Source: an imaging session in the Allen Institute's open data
# Inhibition in the visual cortex of a mouse that cannot wait

This mouse was still learning to report when a flashing picture changed. It caught almost every change, but it also licked at hundreds of pictures that had not changed. Each early lick postponed the next change, so it spent the hour running past long strings of one picture, braking at most flashes.

The inhibitory neurons of its primary visual cortex did not share its mistakes. Their early response more than doubled at a real change and stayed at its ordinary size before a false lick. Meanwhile a minority of them, concentrated just under the cortical surface, were suppressed by each picture and built up activity in the half-second gap that followed. They also crept upward for 20 s or more after a reward. When the mouse stopped running, activity fell at every depth and the build-up between pictures shrank to about a third.

## The circuit and the experiment

Cortical inhibition comes from several families of cells. From other work, parvalbumin cells restrain the cell bodies of excitatory neurons, and somatostatin cells restrain their dendrites. VIP cells mainly inhibit other inhibitory cells. Layer 1, the thin outer sheet where long-range feedback arrives, has inhibitory cells of its own, some of which give prolonged inhibition to the tips of dendrites (Abs et al., 2018, Neuron).

Here the calcium indicator jGCaMP8s was expressed in inhibitory neurons of all families, so no cell's family is known. A two-photon microscope followed eight planes, each 400 µm wide and from 38 to 308 µm deep, about eleven times a second. The account rests on 430 cell bodies, leaving out those near the drifting edge of the field and counting cells seen twice only once. Activity is given as a percentage of a cell's baseline fluorescence, and differences as percentage points.

The mouse, a four-month-old male, was head-fixed on a running disc. It saw one of eight natural pictures for 0.25 s, then grey for 0.5 s, 4,800 times over. Licking just after the picture changed earned water. It did so on 87 of 90 scored changes. It also licked on 39% of the repeats that fell when a change could have come, and 90% of trials ended in an early lick. As a result the picture changed only 95 times, and a typical picture stayed for 32 s.

The mouse ran for 92% of the session, and its running was tied to the screen. Even on flashes with no lick, it slowed on average from 34 to 23 cm/s within 0.3 s and then sped up again. Anything in the cortex that follows the flashes could therefore be following the legs.

## Half the cells follow the picture, and one in eight is suppressed and then ramps up

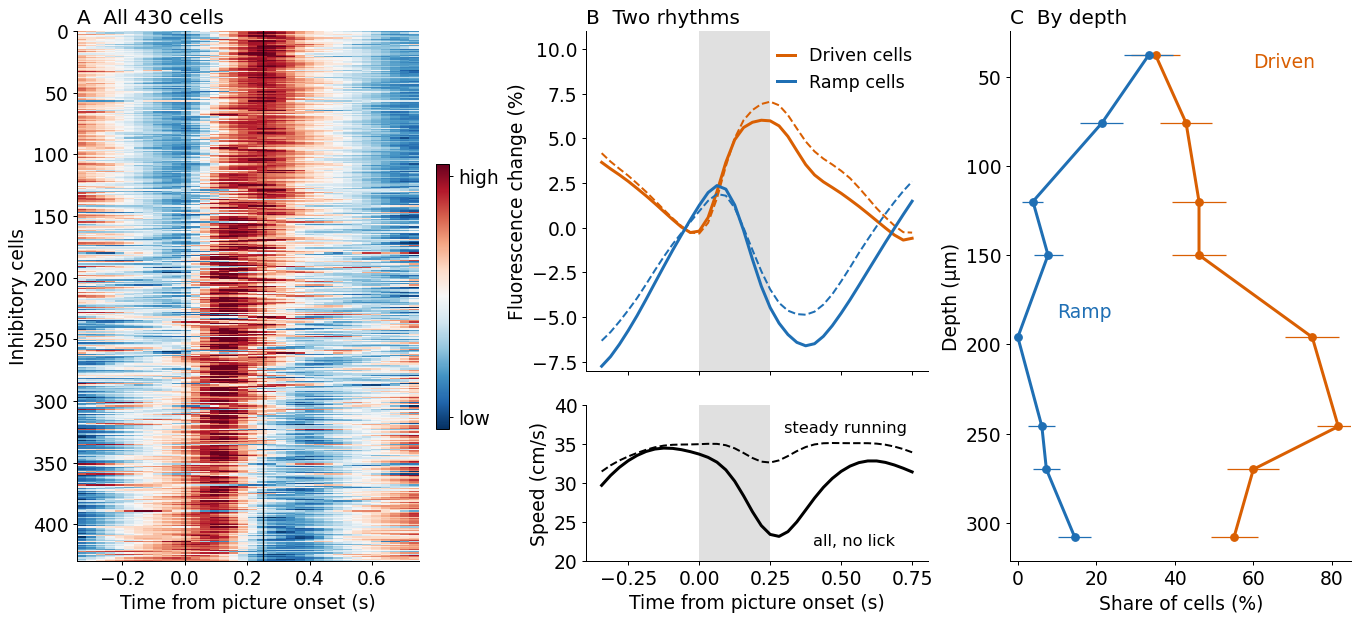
*A: each cell's average cycle, scaled to its own range and ordered using separate trials. B: the two groups, with running speed below; dashed lines show flashes with almost no braking, and grey shading marks the picture. C: where the groups lie.*

With braking allowed for, 233 cells (54%) were driven by the repeated picture. They rose by about 6 points and peaked as it went off. Another 54 cells (13%) were suppressed by it, by about 4 points. All but one of these climbed again through the grey gap, peaked within about 0.1 s of the next picture's arrival, and were then cut down. I will call them ramp cells. The two groups are the ends of a continuum, and about a third of all cells showed some rise late in the gap. A cell's place on the continuum was stable: responses in the first and second half hour correlated at 0.95.

Ramp cells made up 27% of the cells at 38 and 76 µm, roughly layer 1 and its lower border. They were only 5% of the cells between 120 and 246 µm, and 11% in the two deepest planes.

The ramp was not an echo of the mouse speeding up. It spanned about 10 points from trough to peak, and with nearly steady running it kept about nine tenths of its size for the same pictures. Braking did matter for the count, however, since without allowing for it 20% of cells looked suppressed. Light from the surrounding mesh of fibres, the neuropil, matters too. The ramp was visible without any correction for that light in 47 of the 54 cells. Outright suppression was visible in 23 of the 31 in the top two planes, reliably in about half, but in only 2 of the 17 below 200 µm. The superficial group is the secure one.

In trained mice doing this task, VIP cells ramp between familiar pictures and are suppressed when the pictures appear (Garrett et al., 2020, eLife). Cells of the Sncg family are also suppressed by visual stimuli (Bugeon et al., 2022, Nature). This session shows the ramping pattern in a mouse that has not yet learned to withhold its licks, and shows it most often at the very top of the cortex. The likely mechanism is a steady excitatory drive that each picture interrupts by recruiting other inhibitory cells. The ramp could be simple recovery from that inhibition. No flashes were omitted here, so nothing shows that the cells predict the next picture.

## Stopping removes most of the ramp and spares much of the visual response

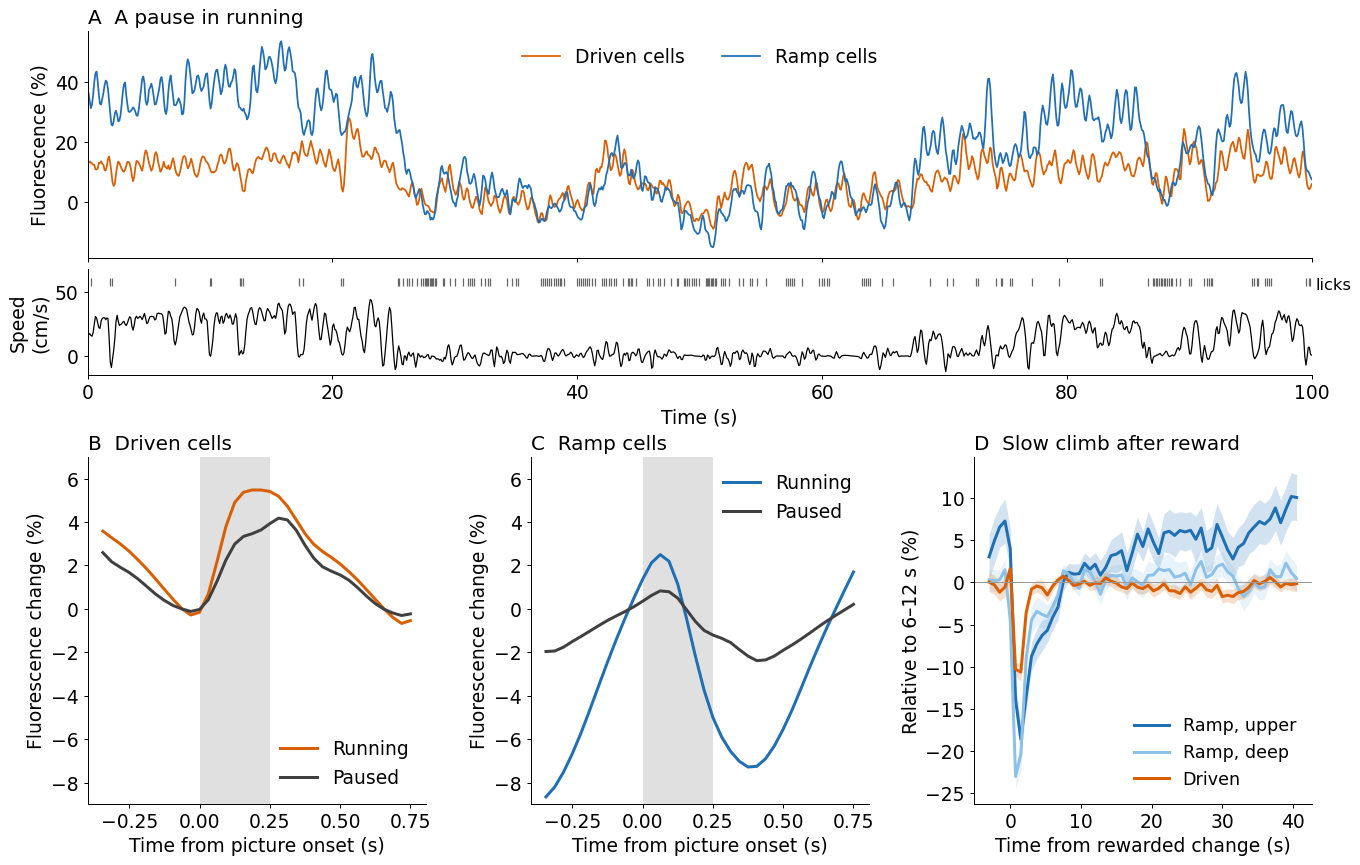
*A: one of eight long pauses. B, C: the flash cycle during running and during pauses, for the same pictures. D: activity after a rewarded change, with ramp cells divided at 200 µm depth. Bands are standard errors.*

Eight times, four of them at a reward, the mouse stopped for 13 to 47 s, usually licking repeatedly at the spout, while the pictures went on flashing. Activity fell reliably in 84% of the cells, including most cells in every plane. Ramp cells, apart from a few deep ones, dropped from about 33% above baseline to about zero, and driven cells from 13% to about zero. Only 3 to 4% of cells rose, mostly at 246 µm or deeper, and few of those rises were visible without neuropil correction.

The two rhythms fared differently. Driven cells kept 78% of their response to the flash, while ramp cells kept 30% of their ramp. Driven cells kept the larger share in seven of the eight pauses. The contrast is smaller, 60% against 37%, if the comparison is with steady running only.

A brief version followed reward. As the mouse halted to drink, 91% of cells fell, ramp cells by 26 points and driven cells by 11. Under 2% of cells were reliably raised one to two seconds after the change. Reward activates most VIP cells across the cortex in an auditory task (Szadai et al., 2022, eLife). If such a signal was present here, the effect of stopping outweighed it.

These falls were not the brain sliding out of focus. Twenty-two cells appeared in two neighbouring planes, so a vertical shift should have brightened one view and dimmed the other. In all 22, both views dimmed, during pauses and after rewards alike.

Locomotion is known to raise activity in VIP, somatostatin and parvalbumin cells during visual stimulation (Pakan et al., 2016, eLife). The pattern here suggests that driven cells get much of their rhythm from the visual pathway, while ramp cells get theirs from interruptions of a drive that accompanies running. Take that drive away and the picture has little left to suppress. Acetylcholine is a plausible carrier, but that is a guess. Stopping, licking and any change in arousal came together in this mouse and cannot be separated.

## Upper ramp cells keep climbing long after a reward

The mouse's impatience produced long waits with one picture and no reward. Driven cells recovered from the drinking dip in about three seconds and then stayed level. The 37 ramp cells above 200 µm recovered more slowly and went on rising (panel D above).

Between 6–12 s and 30–45 s after a rewarded change, they gained a further 6.6 points, with a standard error of 2.0. They rose in 27 of the 32 waits that were long enough and free of pauses. Two thirds of the gain was in place by about 20 s, and the rise after that was not reliable. Neither deep ramp cells nor driven cells changed reliably as a group, and across the population about as many cells drifted down as up. I chose the depth boundary after seeing the data, but the climb also holds for all 54 ramp cells together, at 4.6 points.

Speed and licking changed little over these waits, and allowing for their recent history left a climb of 4 to 6 points. The climb was also present without neuropil correction. Slow drift of the microscope would not be reset by each reward.

The cells need not be timing the wait. Every wait began with a new picture, a reward and a stop to drink, and slow recovery from any of these would look the same. The inhibition they receive might weaken as a picture is repeated, although the level activity of the driven cells gives no support to that. Another guess is a signal of arousal or expectation, arriving in layer 1, that dips with drinking and slowly rebuilds.

## False licks come without a false change signal

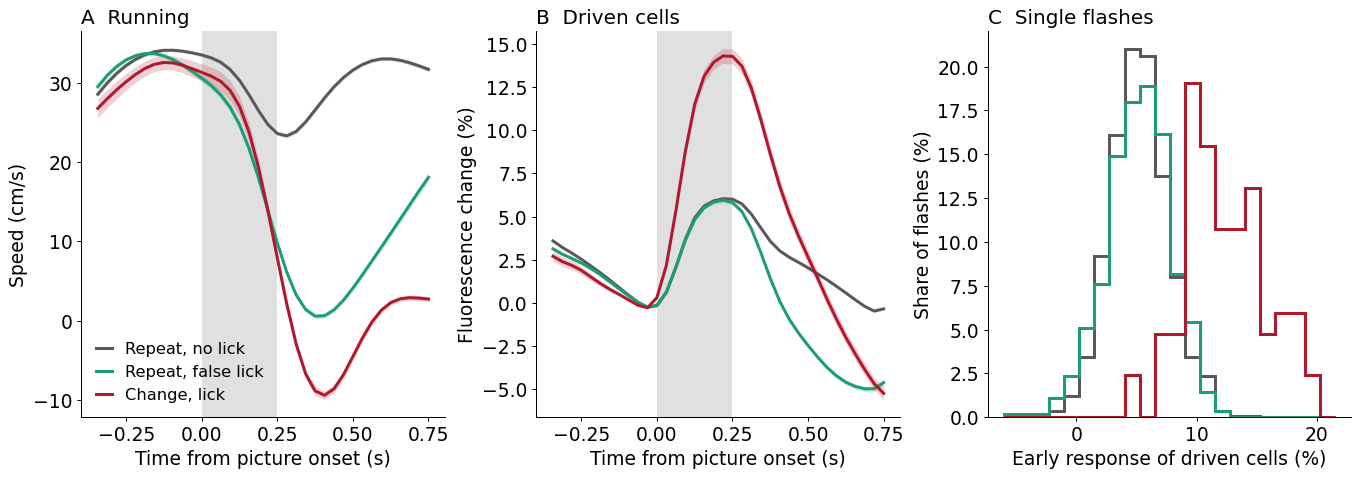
*Running and driven-cell activity on 1,330 repeats without a lick, 551 repeats with a false lick and 84 changes with a lick. The early response is the rise 0.09 to 0.23 s after picture onset.*

From outside, a false lick began much like a correct one. The tongue arrived at a median of 0.36 s after the picture, against 0.35 s for a real change. The mouse braked along nearly the same curve for the first quarter of a second. The two kinds of trial thus compare different visual events under closely matched movement.

At a real change, the early response of driven cells was 12.3 points, against 5.2 for repeats of the same pictures, a factor of 2.4. It exceeded the usual response on 83 of 84 changes. Across the whole population, 63% of cells responded reliably more to a change, including 22 of the 54 ramp cells. Within 0.15 s, well before the lick, the population distinguished a change from a falsely licked repeat with a score of 0.96, where 0.5 is chance and 1 is perfect.

Before a false lick, the early response of driven cells was 1.00 times normal, with 95% limits of 0.96 to 1.04. Its size said nothing about whether the mouse would lick at a repeat, scoring 0.51. Conversely, three of the four changes that drew no timely lick still evoked a full-sized response, though four is too few to lean on.

The cells were not wholly uninformed about false licks. Their activity before the flash predicted one weakly, scoring 0.59. But the mouse's own recent running and licking, together with the picture on show, scored 0.65, and adding the cells gave no improvement. About a fifth of cells also differed slightly in their early response on false licks, some up and some down. This pattern scored 0.70, but it barely resembled a change and added nothing to the braking already under way. Cells seen in two planes tended to shift in opposite directions at those moments, which points to brain movement.

The probable source of the change response is adaptation: inputs carrying the repeated picture weaken, and a new picture arrives through fresh ones. The false licks do not look like occasions when that mechanism misfired. They may arise beyond this circuit, from a readiness to respond that any flash can release. Excitatory cells were not recorded and could tell a different story.

## Each picture sets its own pattern of activity

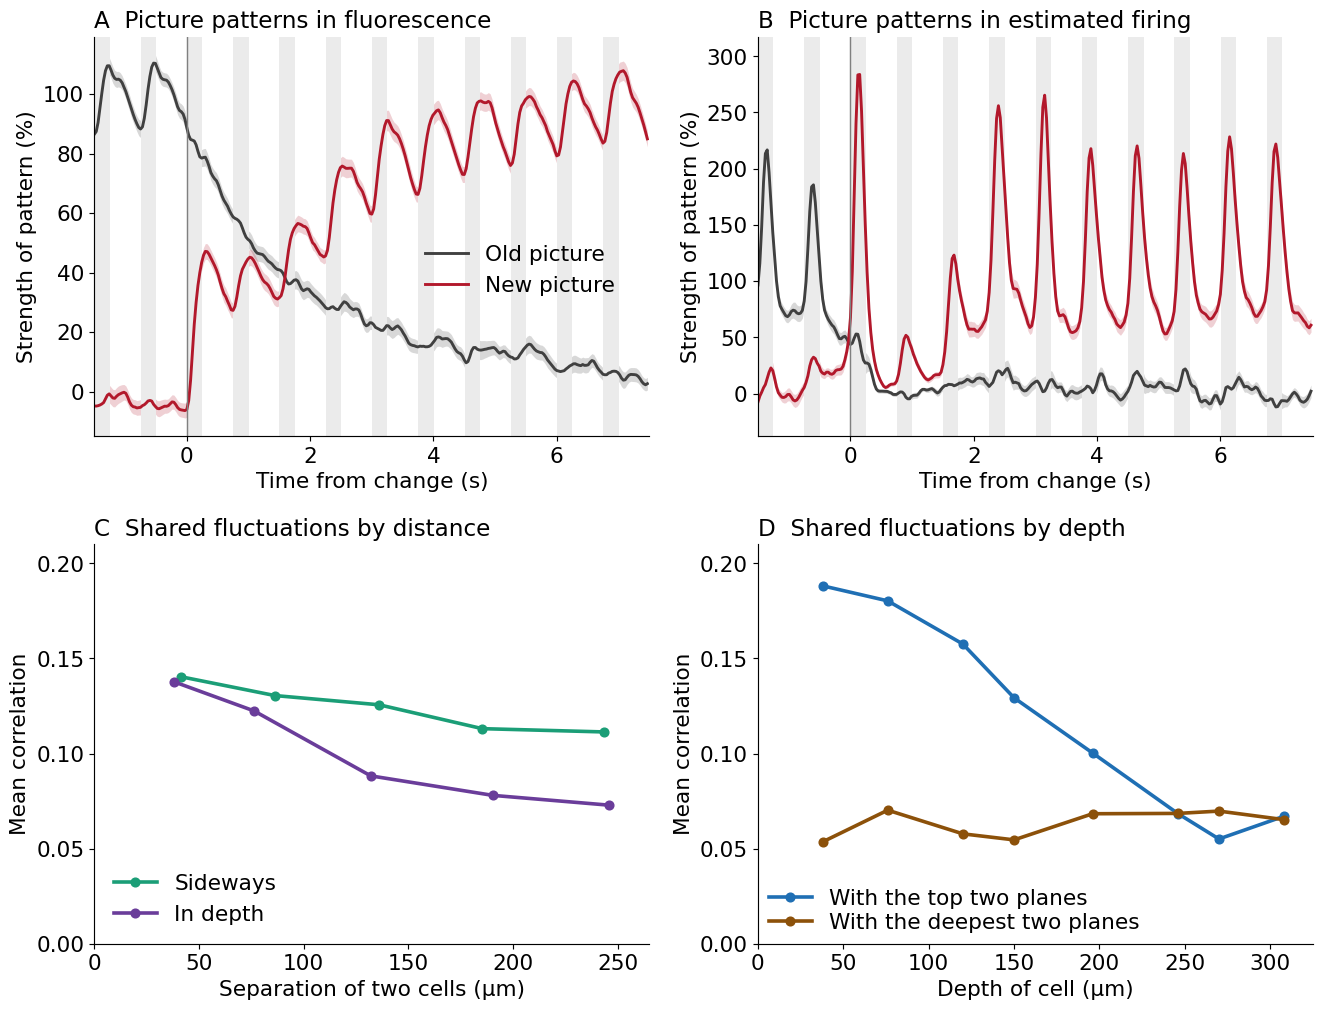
*A, B: the population patterns of the old and new pictures around a change, relative to the old pattern's average strength beforehand; shading marks flashes. C: correlation of cell pairs in different planes, against separation sideways or in depth. D: correlation of cells at each depth with the shallowest and the deepest cells.*

The typical driven cell was broadly tuned, responding to five of the eight pictures. Yet 96% of all cells had an average level that depended on which picture was being repeated. With picture labels shuffled, 3% did. The median cell differed by 21 points between its best and worst picture. In the fluorescence, the flashes were ripples on a plateau whose height the picture set.

At the end of the grey period, the fluorescence pattern kept about four fifths of its peak strength. A single imaging frame taken then identified the picture 99.9% of the time in stretches of the session held out for testing, where chance is 12.5%. The mouse did brake harder for some pictures than for others, but running identified the picture only 21% of the time. During pauses the cells still scored 97%.

After a change, the old picture's pattern took 1.3 s to fall by half, and about 15% remained at five seconds. The new pattern needed five flashes to approach 80% of full strength, a period that includes the stop for drinking.

This looks like a memory of the last picture, but calcium and its indicator outlast the spikes that produce them. In firing estimated by discounting that slow decay, the pattern fell to a quarter or a third of its peak in each gap. The old pattern was gone about half a second after a change, and the new one was at full strength on the first flash. Much of the persistence may therefore be calcium, and only electrical recording could settle it. The firm result is that these cells' activity is specific to the picture, probably because each samples a biased set of excitatory inputs.

## Cells near the surface fluctuate together most

Even during running, with picture, speed and licking accounted for, the cells waxed and waned together over about four to five seconds. One shared fluctuation carried 15% of the remaining variance, against under 1% when the cells' records were shifted in time, and 92% of cells followed it in the same direction. It accounted for 21% of the variance in cells at 120 µm and above, and 7% in the two deepest planes, though that contrast disappeared without neuropil correction. It did not predict false licks. Arousal is the obvious candidate, but no pupil measurement was available to test it.

A second fluctuation, carrying 5%, tended to push ramp cells and driven cells in opposite directions. Pairs of ramp cells correlated at 0.19, pairs of driven cells at 0.11, and mixed pairs at 0.07. The groups defined by the flash thus also keep company from one flash to the next, as expected if each has inputs of its own.

Cells at similar depths correlated at 0.14 when about 40 µm apart and at 0.11 when 240 µm apart. A similar separation in depth halved the correlation, to 0.07 (panel C above). But the cells did not form a stack of separate sheets. Pairs in the top two planes correlated at 0.18, whereas the deepest cells correlated hardly more with each other, at 0.07, than with those at the top, at 0.06 (panel D). With the main fluctuation removed, or without neuropil correction, correlations fell nearly as much sideways as in depth.

Picture preferences also diverged more with depth than sideways. So did the neuropil's, and discounting them erased the effect, so shared input and stray light cannot be told apart.

In this one mouse, dependence on running reached every depth, and driven cells were commonest at about 200 to 250 µm. The top two planes stood apart, holding over half of the ramp cells and the most tightly coupled cells. That would follow if axons spreading widely through layer 1 gave the cells there a common drive.

